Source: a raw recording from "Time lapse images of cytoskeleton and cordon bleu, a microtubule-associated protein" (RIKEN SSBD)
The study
The authors ask how microtubules affect condensate formation and actin assembly by the actin regulator Cobl (cordon-bleu) at epithelial junctions, using cell recordings and assays with purified proteins.

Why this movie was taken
It is the Cobl-without-microtubules condition of a cell-free TIRF actin polymerization assay; companion recordings show actin alone and actin with Cobl plus taxol-stabilized microtubules. Several recordings carry this same caption and appear to be repeats; this one was matched by file name. There are no cells. Actin monomers (1 µM rabbit skeletal muscle actin, 20% Alexa Fluor 488-labelled) were mixed into polymerization buffer with 100 nM purified FLAG-tagged full-length mouse Cobl, at room temperature with 0.5% methylcellulose, on glass coated with inactivated (NEM) myosin to tether filaments. Grey is actin, the only channel; Cobl is not visible. TIRF shows only a thin layer near the glass. Single panel, 512 × 512 pixels, 0.16 µm per pixel (field 82 µm); 91 frames, 10 s apart, 0 to 15 min. The delay from mixing to the first frame is unknown. Images are lightly smoothed with one fixed contrast (gamma 0.85), without bleach or drift correction; brightness is not comparable between movies.

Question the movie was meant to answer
How do the number, length and arrangement of actin filaments near the glass change over time with Cobl present and microtubules absent?

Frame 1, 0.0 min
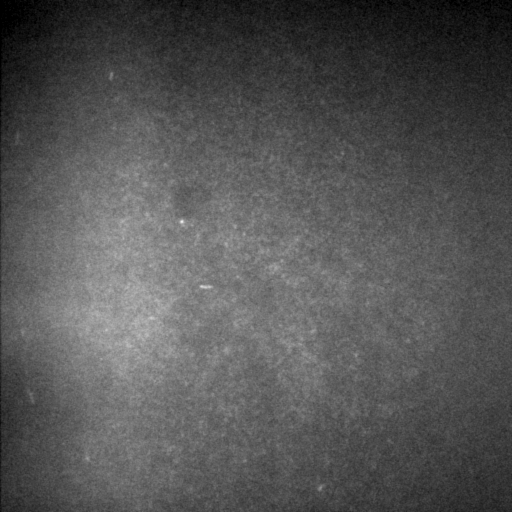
Purified actin is just starting to polymerize here, with no cell to organize it. Actin monomers rarely form a stable nucleus on their own, because dimers and trimers fall apart quickly. Once a nucleus exists, it elongates mainly at its fast barbed end; from published rate constants, 1 µM actin should add roughly 10 subunits per second, or 1.5 to 2 µm per minute. In other work, Cobl's three WH2 domains bind actin monomers and can bring them together into a nucleus, though WH2 proteins can also sequester monomers or sever filaments. NEM-myosin holds filaments without moving them, and methylcellulose keeps them near the glass. The experiment asks how much assembly 100 nM Cobl supports without microtubules.

Nearly all the actin still appears to be unassembled: the labelled pool gives a diffuse haze, uneven probably because of the illumination. Only a handful of short filaments stand out, the clearest about 2 µm long near the centre, with a few fainter rods and bright puncta that could be very short filaments or small aggregates. At the expected rate, that filament needed about a minute or more to grow, so assembly probably began before recording. Cobl is unlabelled, so one frame cannot show whether it nucleated any of them.

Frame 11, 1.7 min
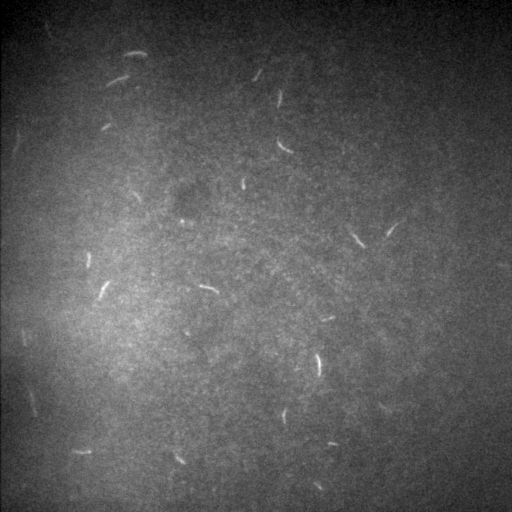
Actin assembly is now well under way, with new filaments accumulating while existing ones elongate. The count near the glass rises from a handful to roughly 25, most about 1.5 to 4 µm long, unbranched, well separated and pointing in all directions. Some start as puncta and lengthen to about 2.5 µm within a minute or so, close to the expected barbed-end rate. The central filament gains only about 1.3 µm, from one end while the other holds still, and mostly late; probably its growing tip was partly out of the TIRF layer or held up by the surface.

Several others appear already 2 to 3 µm long within 10 to 20 seconds, too fast for growth, so they probably formed in solution and were captured by NEM-myosin. The rising count therefore combines nucleation with landing, and cannot by itself measure Cobl's activity. Of the early puncta, some became filaments; the one above the centre did not, and is probably an aggregate.

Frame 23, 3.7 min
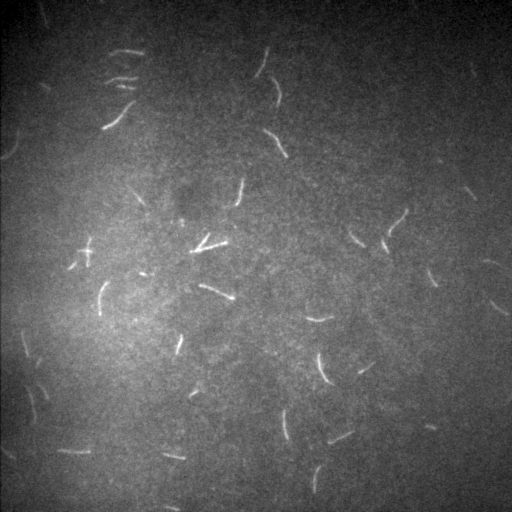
Elongation now contributes as clearly as new arrivals. Filaments that can be followed throughout gain about 2.3 to 2.9 µm in two minutes, each mainly from one end, presumably the barbed end. That is 1.1 to 1.5 µm per minute, or roughly 7 to 9 subunits per second, slightly below the rate expected for 1 µM actin. Cobl may be sequestering a little monomer, but ordinary variation in active actin would explain it equally well. The central filament now keeps pace, so its earlier delay was temporary.

The count rises to about 40 to 45. A punctum left of centre lengthens into a 3 µm filament, as expected for a young filament, while the suspected aggregate still has not grown. Other filaments land: one about 6 µm long arrives within 20 seconds across a shorter neighbour, making a V. This is not a branch, and nothing here supplies Arp2/3. Near the upper left, a landed filament meets another end to end, by annealing or overlap. The network remains sparse and unaligned.

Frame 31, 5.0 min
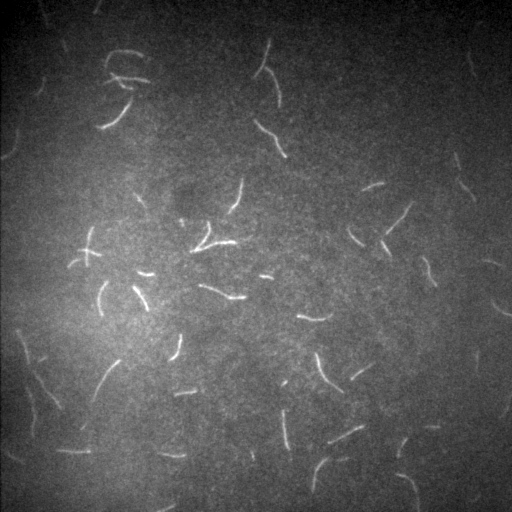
Assembly continues without visible slowing, so the monomer pool is probably still ample. Most filaments that can be followed gain about 1.4 to 2.3 µm in 80 seconds, or 1.1 to 1.7 µm per minute, mainly from one end; this overlaps the earlier rate and gives no clear sign that Cobl slows elongation. A few, such as the curved filament at the left, barely lengthen; their barbed ends may be obstructed at the glass or above the TIRF layer.

The count reaches roughly 55, still partly by landing. One filament between the curved filament and the central one appears about 4 to 5 µm long, then straightens as it settles. Below it, another goes from a short piece to about 8 µm within 10 to 20 seconds, presumably as NEM-myosin captures it along its length. A short newcomer right of the central filament swings round while lengthening, as expected with a single tether. Near the top, a growing end reaches its neighbour, creating a Y by contact, with no sign of bundling.

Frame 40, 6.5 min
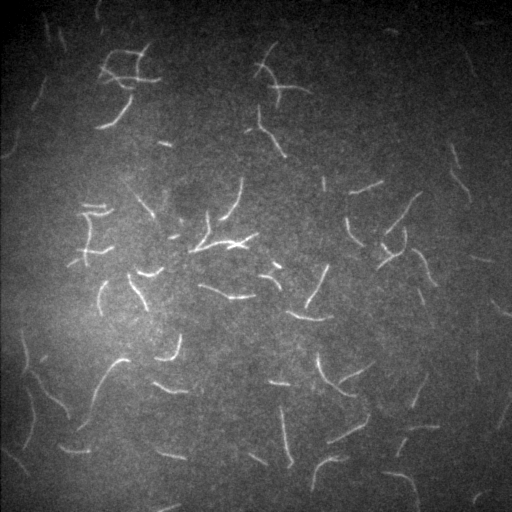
Polymerization holds its pace. Filaments that can be followed gain about 1.5 to 2.5 µm in 90 seconds, or 1.0 to 1.7 µm per minute, so there is still no sign of monomer depletion. None clearly breaks, which gives no support for severing by Cobl. The curved filament at the left again fails to lengthen while its neighbours grow, favouring a locally blocked barbed end.

The count rises to roughly 70. The punctum below centre swings round and lengthens from about 1 to 3 µm, and several new pieces only 1 to 2 µm long appear late. These are probably young filaments, so nucleation seems to continue, though whether Cobl drives it needs the actin-alone comparison. Others land preformed: one of 6 to 7 µm right of centre, one of about 5 µm across the central V. Left of the V, a filament's visible length jumps to about 8 µm within 20 seconds, presumably as it settles. Crossings and a new Y at lower right arise by landing or growth into neighbours, without branching or clear bundling.

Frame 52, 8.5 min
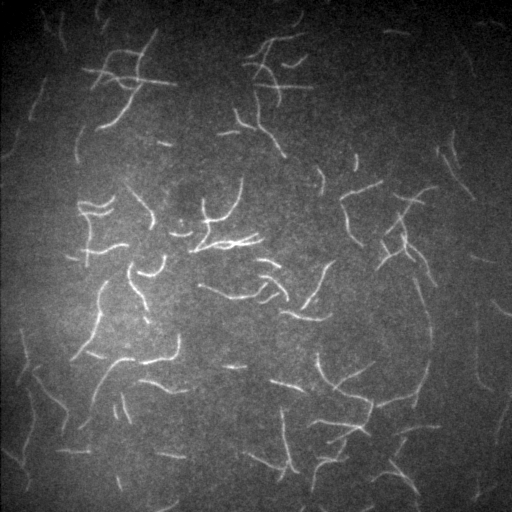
Actin is still elongating, perhaps a little more slowly. Most filaments that can be followed gain 2.1 to 2.7 µm in two minutes, or 1.0 to 1.4 µm per minute. That fits within the lower part of the previous range, so monomer depletion may be starting but is not established. A roughly 2 µm filament at upper left does not lengthen, so a few ends probably remain blocked.

The count reaches roughly 85, and filaments increasingly touch. A filament that lands about 7 µm long within 20 seconds keeps growing and meets the lower end of the short curved filament at the left, making a continuous line of about 14 µm by annealing or overlap. A growing end reaches the V's upright arm, adding a contact Y. Two filaments beside the V cross at a shallow angle, which is not a lasting bundle.

Below centre, a short filament turns and then holds its position while lengthening, probably as more NEM-myosin tethers catch it. A fragment appears beyond another filament's end, but that filament has not shortened, so landing explains it better than severing.

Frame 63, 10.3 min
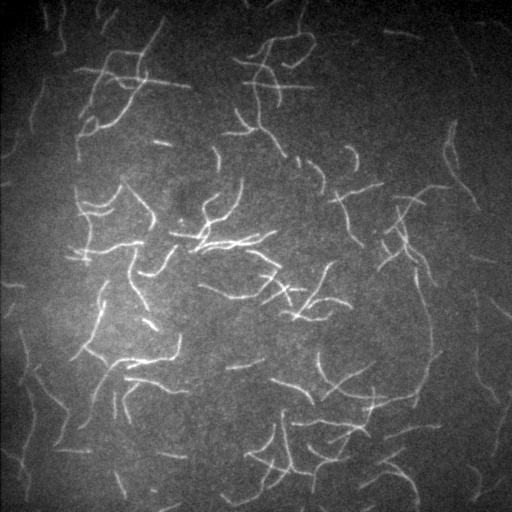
Actin assembly continues at much the same rate. Most filaments that can be followed gain 1.8 to 3.0 µm in 110 seconds, or 1.0 to 1.6 µm per minute, mainly from one end, so monomer is probably still plentiful. A few, such as two short, nearly straight filaments at lower left, barely lengthen. In other work, dense NEM-myosin tethering strongly affects how often barbed ends pause in this kind of assay (PMC4375888), so these stalls need no capping by Cobl.

The count nears 100. Preformed filaments of about 7 to 11 µm are captured within 20 seconds along the lower edge and right of centre, while pieces of 1 to 2 µm still appear, consistent with continuing nucleation.

The fragment left of centre lengthens to about 3 µm as a separate filament, favouring landing over severing. The 14 µm line at the left now shows two ends side by side, so overlap explains it better than annealing. Below the V, a growing end reaches another filament's non-growing end, a geometry that could permit annealing. Contacts multiply without clear bundling.

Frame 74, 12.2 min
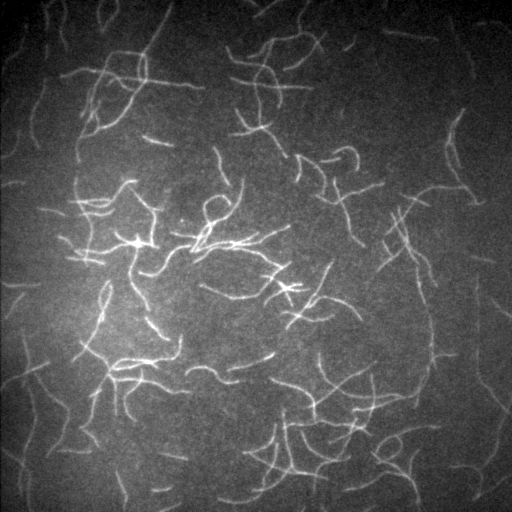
Polymerization continues at much the same rate, so monomer is still available. Most filaments that can be followed gain 1.7 to 2.4 µm in 110 seconds, or 0.9 to 1.3 µm per minute, mainly at one end. A short rod at lower left stays near 4 µm, again suggesting a blocked barbed end.

The count is roughly 110. Two tiny pieces, at lower left and upper right, lengthen to about 3 µm, as expected of recently nucleated filaments, while an S-shaped filament of about 9 µm is captured preformed below centre within 20 seconds.

Growth now increasingly produces contacts. A central filament curls into a loop, and an S-shaped one left of it reaches the V. Two star-like hubs gather several ends. In the left one, two growing tips meet, a preformed piece of about 3.5 µm lands beside them, another tip arrives, and a tip emerges on the far side growing at the ordinary rate, so its bright centre is probably crossing and overlap. Cobl clusters cannot be excluded, because Cobl is not visible. At lower left, a piece of about 4.5 µm appears within 10 seconds at the tip of a long filament, making it look kinked. The older filament has not shortened, so a newly landed filament explains this better than severing.

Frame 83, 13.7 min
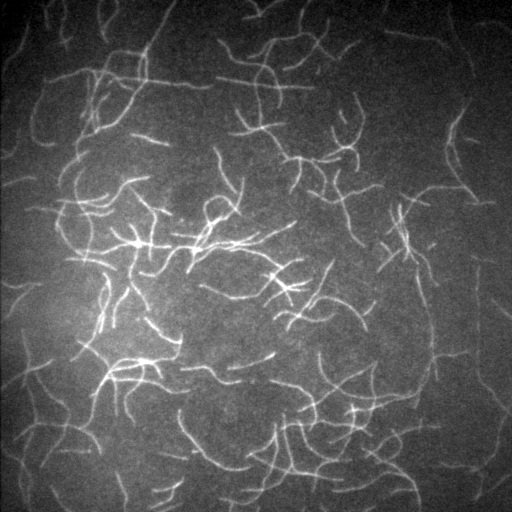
Actin keeps assembling: filaments that can be followed gain about 1.4 to 2.2 µm in 90 seconds, or 1.0 to 1.4 µm per minute, mainly at one end. That is slightly below the 1.1 to 1.7 µm per minute at 5 min, so modest monomer depletion is possible, but most growth continues. The 4 µm rod at lower left remains stalled, supporting a blocked barbed end.

The count is about 120. Below centre, a filament goes from about 3 to 15 µm within 40 seconds, far faster than growth, as NEM-myosin presumably captures it progressively along its length. The piece that had made a kink at lower left is captured the same way: within 30 seconds it runs about 15 µm across its older neighbours, so it was a landing filament and not a severed one. Another of about 7 µm lands within 20 seconds beside the two overlapping filaments at the left, whose crossing ends enclose a narrow eye. New 2 µm pieces at upper right suggest continuing nucleation.

Growing ends make more contacts, including with the central loop. At right, shallowly crossing filaments draw closer; methylcellulose crowding could favour this, but lasting bundling is unproven.

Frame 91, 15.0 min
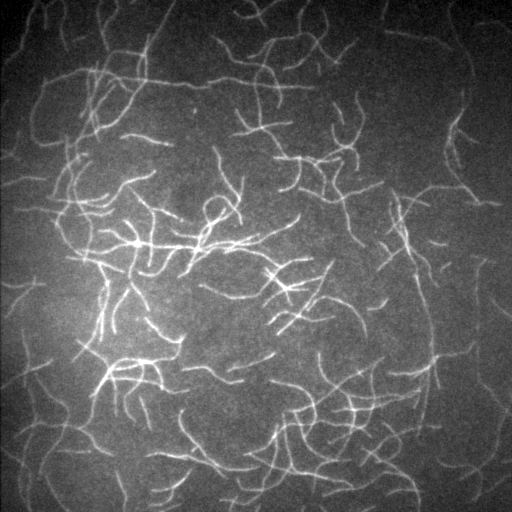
Actin assembly ends the recording still running near its earlier pace, so most of the monomer was probably not exhausted. Filaments that can be followed gain roughly 1.3 to 2 µm in 80 seconds, or 1.0 to 1.5 µm per minute, mainly at one end. Two neighbours just below centre hardly lengthen, probably with obstructed barbed ends.

The count rises slightly, to perhaps 125. Near lower left, a preformed filament of about 4.5 µm lands within 20 seconds. Below it, the visible line along the stalled 4 µm rod stretches to about 13 µm within 30 seconds while the rod's actin signal more than doubles. The rod has therefore not resumed growth; a long preformed filament is being captured over it and across the curved filament beyond.

Near the top, a growing end meets another filament end to end, by annealing or overlap. Right of centre, a short filament swings away from an arc it touched, so that Y was only a loose contact. Short pieces at right suggest nucleation continues.

Without microtubules, the outcome is a loose, crossing, unaligned network without clear branching or lasting bundling; Cobl's contribution requires the actin-alone comparison.

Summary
Purified actin assembles here by slow nucleation followed by nearly steady elongation. At 0.0 min only a few short filaments lie near the glass. The count rises to about 25 by 1.7 min, 40 to 45 by 3.7 min, 85 by 8.5 min and roughly 125 by 15.0 min. Filaments that can be followed grow mainly from one end, presumably the barbed end, at about 1.0 to 1.7 µm per minute. The average drops only modestly, from about 1.4 before 6.5 min to about 1.2 later, so some monomer may be used up but growth never stops. Short pieces that lengthen from puncta suggest continuing nucleation, while filaments that appear already several µm long, or stretch to 13 to 15 µm within 30 to 40 seconds, must have formed in solution and landed, presumably caught by NEM-myosin. Tethered filaments bend or curl as they grow, and one has formed a loop by 12.2 min. From about 8.5 min, growing and landing filaments increasingly meet, making Y-shaped contacts, overlaps and star-like hubs. No severing or branching is established, and the contacts do not mature into convincing bundles.

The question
The movie answers the descriptive question. With Cobl and without microtubules, filament number rises from a handful at 0.0 min to about 125 at 15.0 min. Length increases from mostly 1.5 to 4 µm at early times to many filaments near 10 µm. The arrangement changes from sparse and separated (3.7 min) through scattered contacts (8.5 min) to a crossing, unaligned network (12.2 and 15.0 min). Late counts and lengths are approximate because overlaps hide ends, and landing inflates the count as a measure of nucleation.

Companion recordings suggest that Cobl alone adds little. In the same central area at 3.7 min, two Cobl recordings show about 30 and 43 filaments against 12 and 17 in two of actin alone. By 15.0 min, however, visible filament length is similar (about 870 to 1060 µm with Cobl, 840 to 950 µm without), and most actin-alone ends elongate at a similar 1.0 to 1.7 µm per minute. The actin-alone growth curves nearly overlay this one when shifted by 2 to 2.5 min. The early lead could therefore be extra nucleation or simply the unknown mixing delay. One recording with Cobl and microtubules reaches about 2000 µm, roughly double; microtubules without Cobl are not among the recordings.

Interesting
1. Net filament gain falls from roughly 10 per minute early to about 5 or fewer late, although elongation slows only slightly. Nucleating activity might decline before monomer does, but overlap or filled tethers could explain it equally well. Confidence is moderate in the trend and low in the cause. Test: track each new filament by its starting length, and add fresh Cobl or tethers late.

2. Some filaments stall while neighbours grow: a rod at lower left grows at about 1.3 µm per minute, halts at about 5 µm near 3.3 min and hardly changes to 15.0 min. A filament of about 5.5 µm stalls similarly in an actin-alone recording, so Cobl is not required. NEM-myosin density strongly affects barbed-end pausing in such assays (PMC4375888), and damaged actin or a surface obstacle is also possible. Confidence is high in the stall and low in the cause. Test: compare stall frequency with and without Cobl while varying tether density.

3. Two hubs, left of and just right of centre, persist from 12.2 to 15.0 min as more filaments meet there. The left one forms as growing tips meet, a filament lands beside them and one tip emerges growing on the far side, so chance overlap is likeliest. Bright crossings, and even thick bundle-like overlaps, also form in actin alone. Confidence that Cobl or myosin clusters hold the hubs is low. Test: two-colour TIRF, with randomized filament positions as the null model.

